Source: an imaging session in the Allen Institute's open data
# A motor cortex neuron that fired as licking began, while its background glow earned the water

For nineteen minutes, the brightness of one neuron in a mouse's motor cortex pulled a water spout toward the animal's mouth. The mouse was rewarded on 90 of 105 trials, and the neuron flared just before the water came. That looks like a mouse that has learned to command a single cell.

The timing suggests something else. The neuron flared when the mouse began to lick, by which time the spout had already covered about six of its seven millimetres. Most of the journey was paid for by the cell's resting glow, which sat above the task's threshold and rose and fell with that of other cells in the field. The other cells, meanwhile, followed events that the task treats as incidental. Many responded when the spout was taken away, and one stayed active for seconds after a drink.

## The circuit and the task

Layer 2/3 of motor cortex receives input from the sensory cortex and passes signals to the deeper neurons that drive movement. In a brain-computer interface, the experimenter gives one of its cells, the conditioned neuron, an artificial muscle. In the published version of this task, mice raise that neuron's activity within tens of trials, most other cells change little, and brief bursts deliver most of the spout's movement in the last second (Daie and colleagues, 2026, preprint).

Here 32 hand-picked cells were imaged 58 times a second, 150 micrometres deep in the primary motor cortex of a male mouse nearly three months old. Water restriction had begun only four days earlier, so training was probably at an early stage. The mouse carried the gene-editing enzyme Cas9, but its records name no edited gene, calcium indicator or labelled cell type. Brightness stands in for firing, and it includes light from the neuropil, the mesh of axons and dendrites around each cell. Percentage changes are relative to a cell's baseline brightness.

After 104 seconds of rest, the trials began. A tone opened a ten-second window, during which the spout advanced at a speed proportional to the conditioned neuron's brightness above a threshold. If it arrived in time, a lick released water. At least three seconds later, once the neuron was quiet, the spout withdrew. The gain, meaning speed per unit of brightness, was cut to 71% after 40 trials and to 54% after another 31. The signal that drove the spout followed the neuron's trace throughout, which ties the imaging to the behaviour within a few hundredths of a second.

## What moved the spout

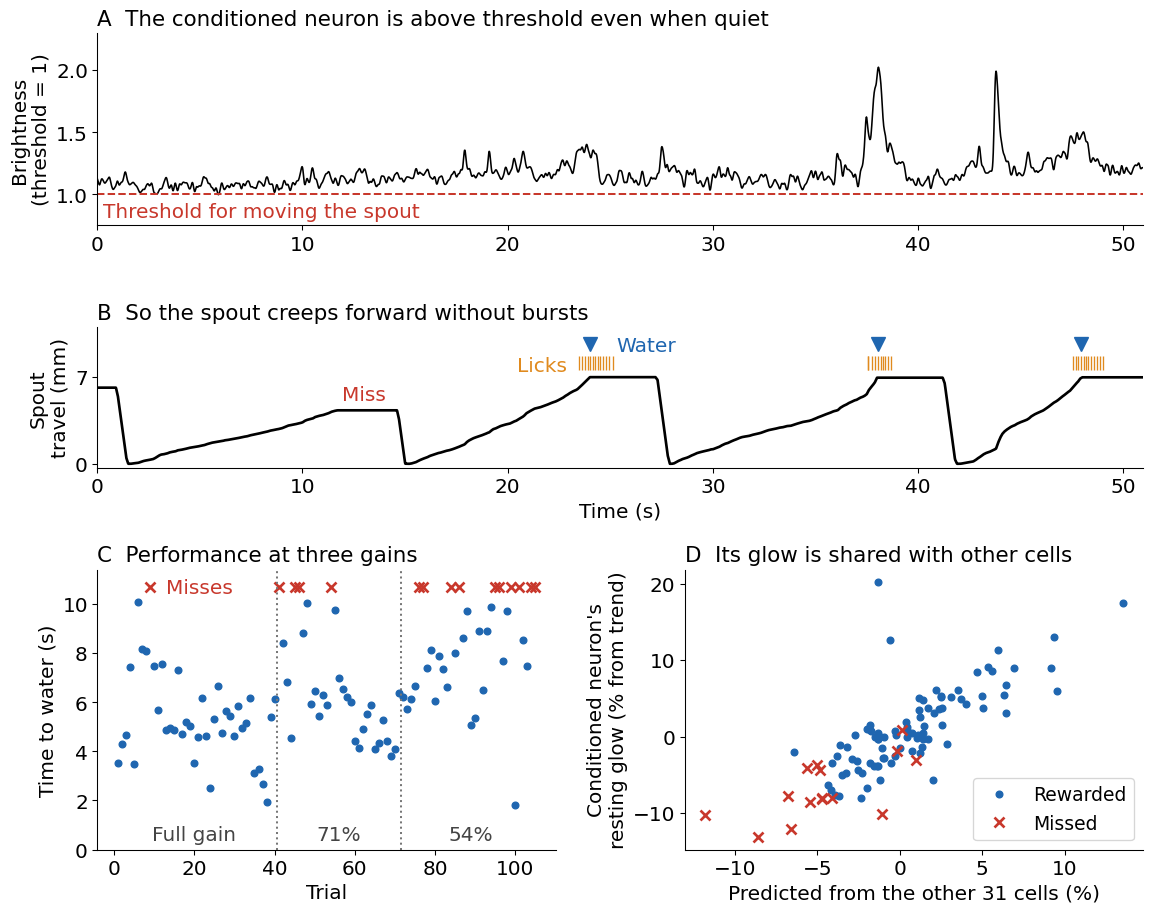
**1. The neuron's resting glow did most of the work.** In the published protocol the threshold is the cell's median brightness at rest. Here it lay 19% below that median, and the cell was above it 95% of the time. The spout therefore crept forward even when the neuron showed no sign of bursting (panels A and B). The cell's floor, the level to which it returned between events, supplied 57% of all travel.

Running the recorded brightness back through the task's rule reproduces the outcome of 101 of the 105 trials and yields 94 successes. With every peak cut off at 20% above the floor, it still yields 92, and the typical trial lengthens only from 5.9 to 6.2 seconds. With the trace slid in time, so that it bears no relation to the tone, it yields about 90. With the threshold at the resting median, it yields 17.

Even the activity recorded before the task would have succeeded on 100%, 97% and 45% of trials at the three gains, the last figure falling to 18% without an unusually bright first half minute. The mouse achieved 98%, 87% and 71%. Only at the lowest gain did it beat its own resting activity. The mechanism is simple accumulation: a small, steady excess lasting six seconds outweighs a large burst lasting a fraction of one.

**2. A slow signal shared among cells separated successes from misses.** The glow during the spout's approach varied by about 6% from trial to trial, and it was about 8% lower on misses. Because the threshold sat just beneath it, such small changes had large effects on speed.

These changes were not private to the conditioned neuron. Seven other cells rose and fell with it, with correlations of 0.54 to 0.69, and a few moved the opposite way. The other 31 cells together predicted 60% of the variance in its glow, on trials not used to build the prediction (panel D). Eleven of the 15 misses fell in the third of trials with the lowest predicted glow, and none in the highest third. These figures leave out one exceptional trial, which the neuron won in 1.8 seconds with a sustained burst that the other cells did not predict. Including it cuts the 60% to 15% or less.

My guess is that the shared signal is arousal, seen largely through the neuropil. The same seven cells were 15 to 24% brighter in the first seconds of imaging than a minute later, as might happen if the start of scanning alerted the mouse. No pupil or body measurement was available to test this. Brain movement, measured only once a second, predicted just 4% of the variance overall. In the last third of the session, however, the glow changed in abrupt steps and tracked how well the image matched its reference. The same cells carried the signal early and late, so shifts of focus remain a rival explanation throughout.

**3. The bursts came with licking, too late to matter much.**

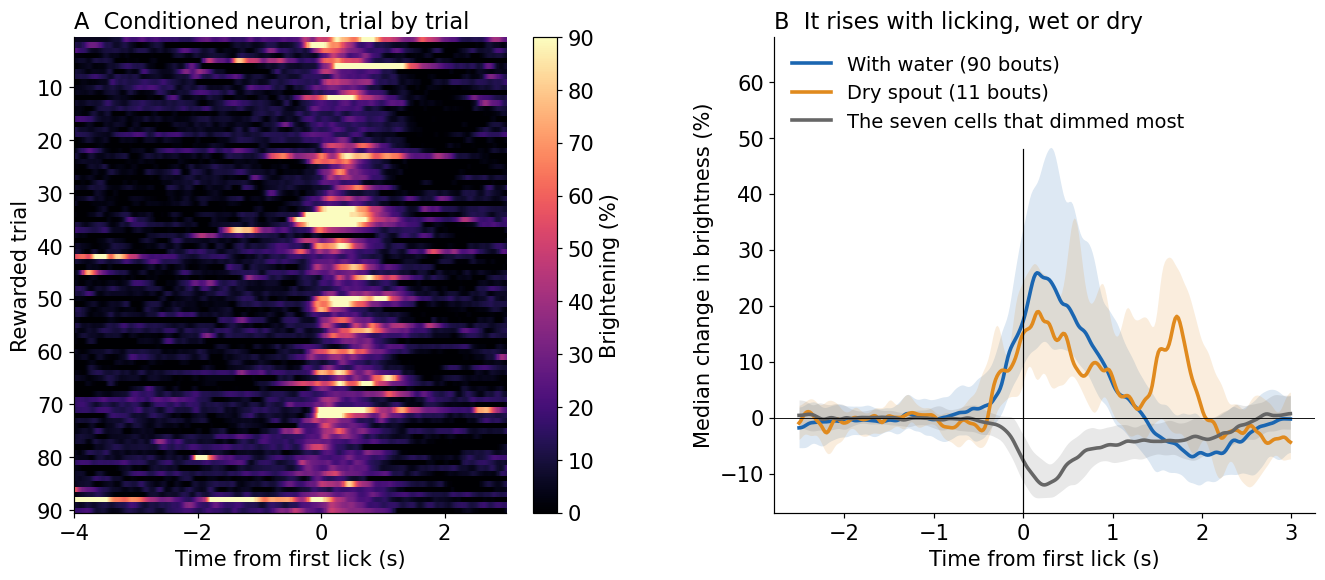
The conditioned neuron produced 68 large bursts, each more than 50% above baseline. Of these, 54 fell in or immediately around bouts of licking, which took up 22% of the session. Only eight fell during the long approach of the spout. The burst rate was about 13 a minute around licking and under one a minute during the approach.

The mouse licked before the spout had arrived on 87 of 90 rewarded trials. Its tongue first touched a median of 0.48 seconds before the reward, with 1.1 millimetres still to go; any earlier licks that fell short went unrecorded. The neuron reached half its peak 0.14 seconds before that touch, and it averaged 32% brighter over the next half second. It brightened on 86 of the 90 trials, though only 43 carried a large burst. It was the strongest of nine cells that brightened with licking, the next rising 24%.

Water was not needed. In 11 bouts of licking at a dry spout, the neuron rose by a median of 11% over the same half second, against 23% in rewarded bouts, with wide scatter in both (panel B). Its two largest bursts of the task, 184% and 168%, peaked just after time had run out, while the mouse licked at a spout that had stopped short.

Two duller explanations account for part of this. First, any cell that drives a spout tends to be bright when the spout arrives. Time-shifted traces show such a bump, reaching 20% above baseline in the last half second, but the real one reached 37%. They also place about 40% of bursts around the spout's arrival, against two thirds for the real trace. Second, licking moved the brain. The image was displaced, typically by about four micrometres, in 69% of measurements during licking and 10% at quiet times. Seventeen cells dimmed by up to 14% as licking began, which I attribute mainly to that movement. The conditioned neuron's smaller responses, including the typical dry one, could be movement too. Its bursts were far larger, however, and its response was no greater on trials when the other cells dimmed more.

The neuron may take part in launching a lick or an accompanying postural adjustment, or it may respond to the spout nearing the face. Either way the interface adds a short positive feedback loop: the spout comes close, the neuron fires, and the spout jumps the last millimetre.

**4. Performance recovered once, without any growth in bursting.** After the first cut in gain, the median trial shortened from 8.6 seconds over the first ten trials to 4.7 over the last ten (panel C of the first figure). The neuron's glow rose by 12% in that stretch, the second largest rise among the 32 cells. This is the session's best evidence for learning.

Yet the other cells predicted about three quarters of that rise. After the second cut, performance worsened, and five of the last ten trials were misses. Large bursts occurred 3.9, 3.7 and 2.9 times a minute at the three gains. The response at licking was present from the first trials and did not grow, and bursts did not move earlier into the approach.

The mouse may have compensated by changing its general state, or the shared signal may have wandered upward by luck. Either way, this session does not show the selective strengthening reported in other mice. A plausible reason is that there was little to teach it. When water arrives with or without a burst, reward says almost nothing about which cell matters.

## What the other cells followed

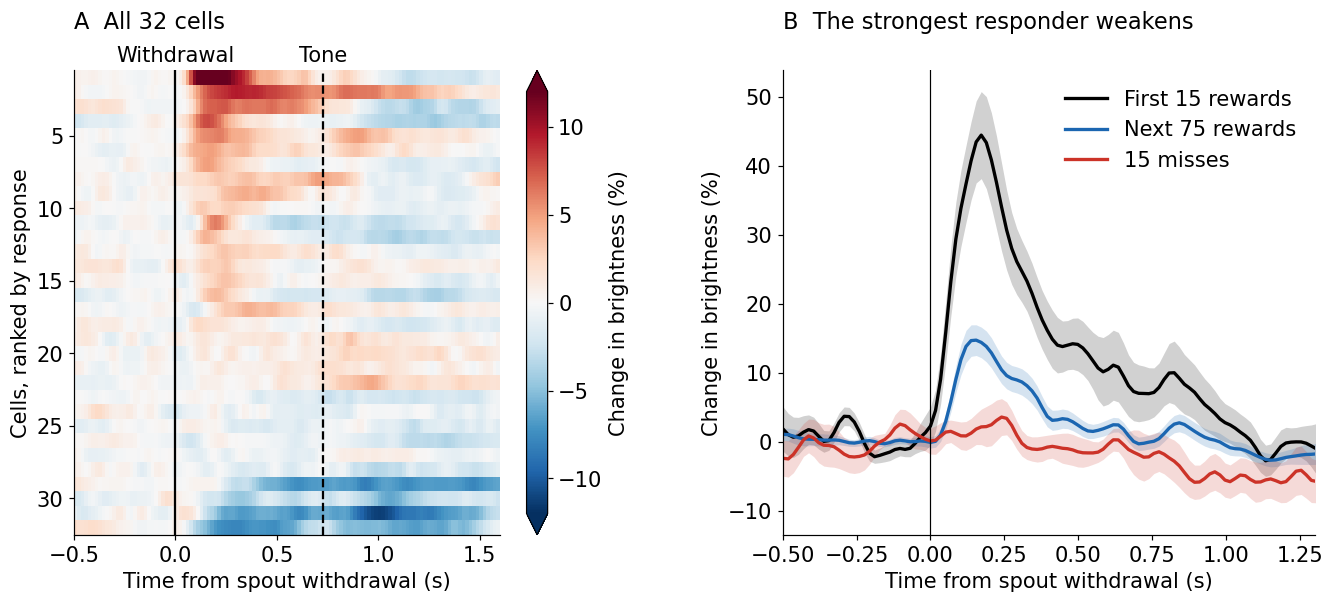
**5. The departing spout drove the circuit more strongly than the starting tone.** The spout pulled back about 0.7 seconds before each tone. Within 0.35 seconds of its first movement, 15 of the 32 cells brightened and three dimmed, beyond what randomly shifted timing produces. With an earlier baseline the count of brightened cells is 11. The tone brightened only four, though it lasted just a tenth of a second and came as the first response was fading. Seven of the clearest responders reached half their peak 0.09 to 0.16 seconds after withdrawal began. The pattern across cells was nearly the same on odd and even trials, with a correlation of 0.9, and the image shifted no more often after withdrawal than before it.

Most responses were only a few percent and could include neuropil. One cell stood apart. It gave a sharp event at 13 of the first 15 withdrawals that followed a reward, then at only 22 of the next 75. Its response, averaged over 0.3 seconds, fell from 33% to about 10% within roughly three minutes and stayed there. Fading of the image cannot explain this, since its resting brightness changed by only 4% over the whole session. But its events at other times, mostly during the spout's approach, fell in about the same proportion, from 13 to 5 a minute. The cell thus quietened generally, perhaps as the task lost its novelty. Another responder held steady at about 6% throughout.

The weakening cell gave an event at just one of the 15 withdrawals that followed a miss, whereas the second strongest responder answered about equally after either outcome. Misses were few and mostly late, so this contrast is tentative.

Such short delays suggest sensory input, from the spout brushing the face or from the sound of its motor, although a quick facial movement would also fit. The published task even mounts a pole on the spout for the whiskers to feel. In whisker motor cortex, stimulating the sensory cortex is known to excite layer 2/3 at short latency (Sreenivasan and colleagues, 2016). For these cells, the clearest sign of a new trial was the spout leaving.

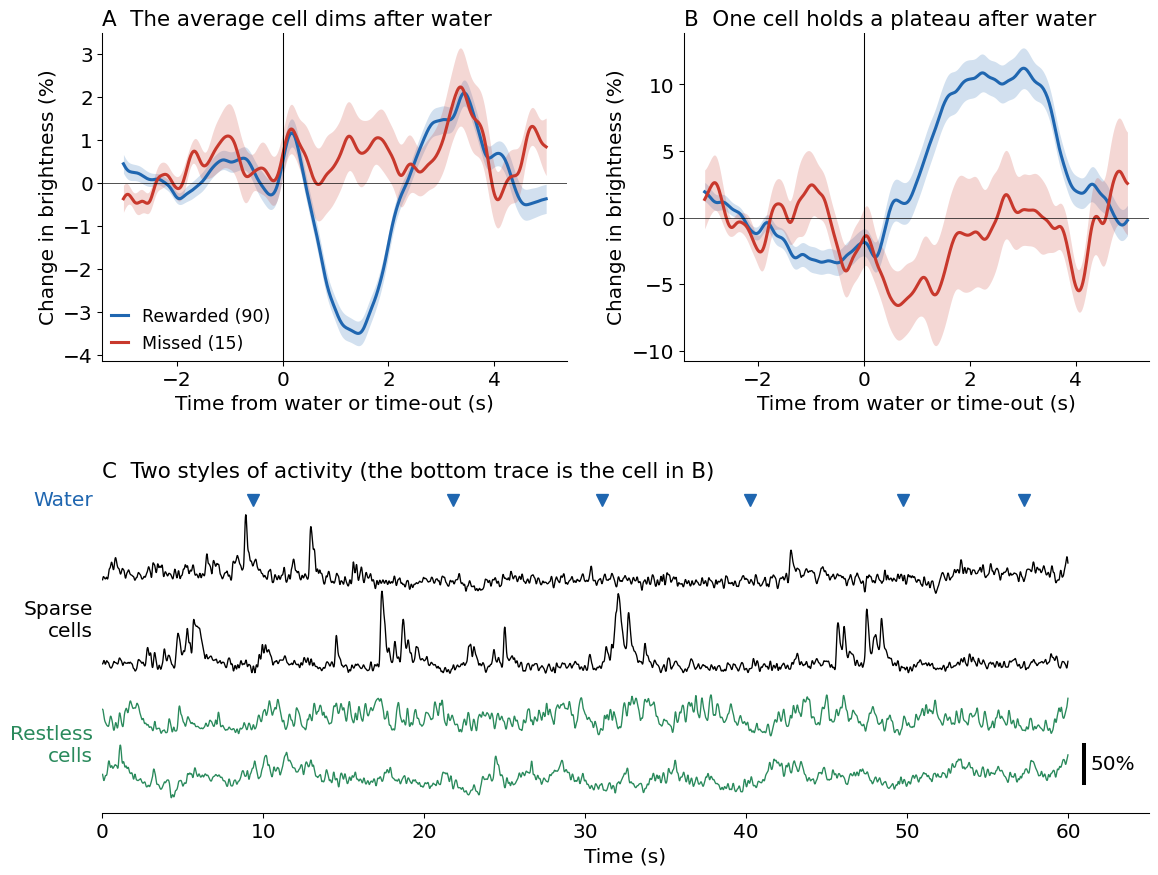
**6. After water most cells dimmed, while one stayed active.** A usually quiet cell favoured the moment of delivery. It fired within 0.4 seconds of the water on 19 of 90 trials, where its firing during licking alone predicts about eight. It could have been responding to the drop or to the click of the valve.

A trough followed. Between one and two seconds after water, as licking ended, 20 of the 32 cells dimmed. The average fall across all cells was 3%, deepest at 1.5 seconds, and it appeared on 80 of 90 rewarded trials. Misses produced no such fall (panel A).

It is tempting to call this inhibition by reward, but the evidence is weaker than that. Dry licking produced a smaller dip that could not be reliably told apart from it. Sharp events in the sparsely active cells barely declined, from 2.0 to 1.7 a minute. The trough is thus mainly a loss of steady glow. A pause in ongoing input could cause it, and so could widened blood vessels absorbing light.

Against this background, one cell climbed to a plateau about 10% high, lasting from 1.3 to 3.6 seconds after water (panel B). It outlasted the licking and dropped when the spout withdrew. After misses the cell changed by −1% over the same period, and during eight dry bouts on missed trials it fell by 15%. Licking alone therefore does not explain the plateau, and a general darkening of the tissue cannot. Another cell first dimmed by 7% with the rest, then rebounded to 9% above its earlier level in the third second.

Outcome signals have been described in layer 2/3 of mouse motor cortex during reaching (Levy and colleagues, 2020). The plateau cell may carry a similar brief record of success, or it may follow swallowing and mouth movements that the lick sensor misses. Its plateau shrank from 15% to 6% between the first and last thirds of the rewards. That would fit waning thirst, though a rise in its level before reward accounts for nearly half of the change.

**7. The cells ranged between two styles of activity.** Twenty-one cells were sparse (panel C). They lay quiet between sharp events, which typically rose 42% and lasted 0.27 seconds at half height. Counting events above 30%, the median cell produced 1.9 a minute, with a range from 0.6 to 8.1. Smaller events, probably including many single spikes, go uncounted.

Ten cells were restless. They fluctuated continuously, with broad peaks lasting 0.5 to 0.8 seconds and little sign of a quiet floor. The boundary was not sharp, and the conditioned neuron fell between the groups, at 0.38 seconds. Away from licking, the cells were largely independent from moment to moment, with a median correlation of 0.06 between pairs.

The slow responses to task events belonged mostly to the restless group. It contained the plateau cell, the rebounding cell, all three cells suppressed by withdrawal, and the four that dimmed most after water. The sparse group contained the weakening cell, the cell that favoured delivery, and all seven that shared the conditioned neuron's glow. Fast-spiking inhibitory neurons are known to fire at high rates while giving only about 3% of brightening per spike with recent indicators (Zhang and colleagues, 2023), which would produce traces like the restless ones. Some of these cells may therefore be interneurons, with the sparse cells being pyramidal. That is a guess from the shape of their signals alone.

## What this session adds

This is one mouse and a small, chosen sample of cells. Ten of them faded by more than 20% during the task, probably for optical reasons, so slow changes deserve less trust than responses locked to events.

Within those limits, the cells marked a regular sequence: the start of licking, the arrival of water, the seconds after drinking and the departure of the spout. The conditioned neuron had its own place in that sequence from the first trials and kept it. Its burst just before reward resembled a learned command, but the water depended far more on a threshold set beneath its resting glow, and on slow swings in that glow that other cells shared.

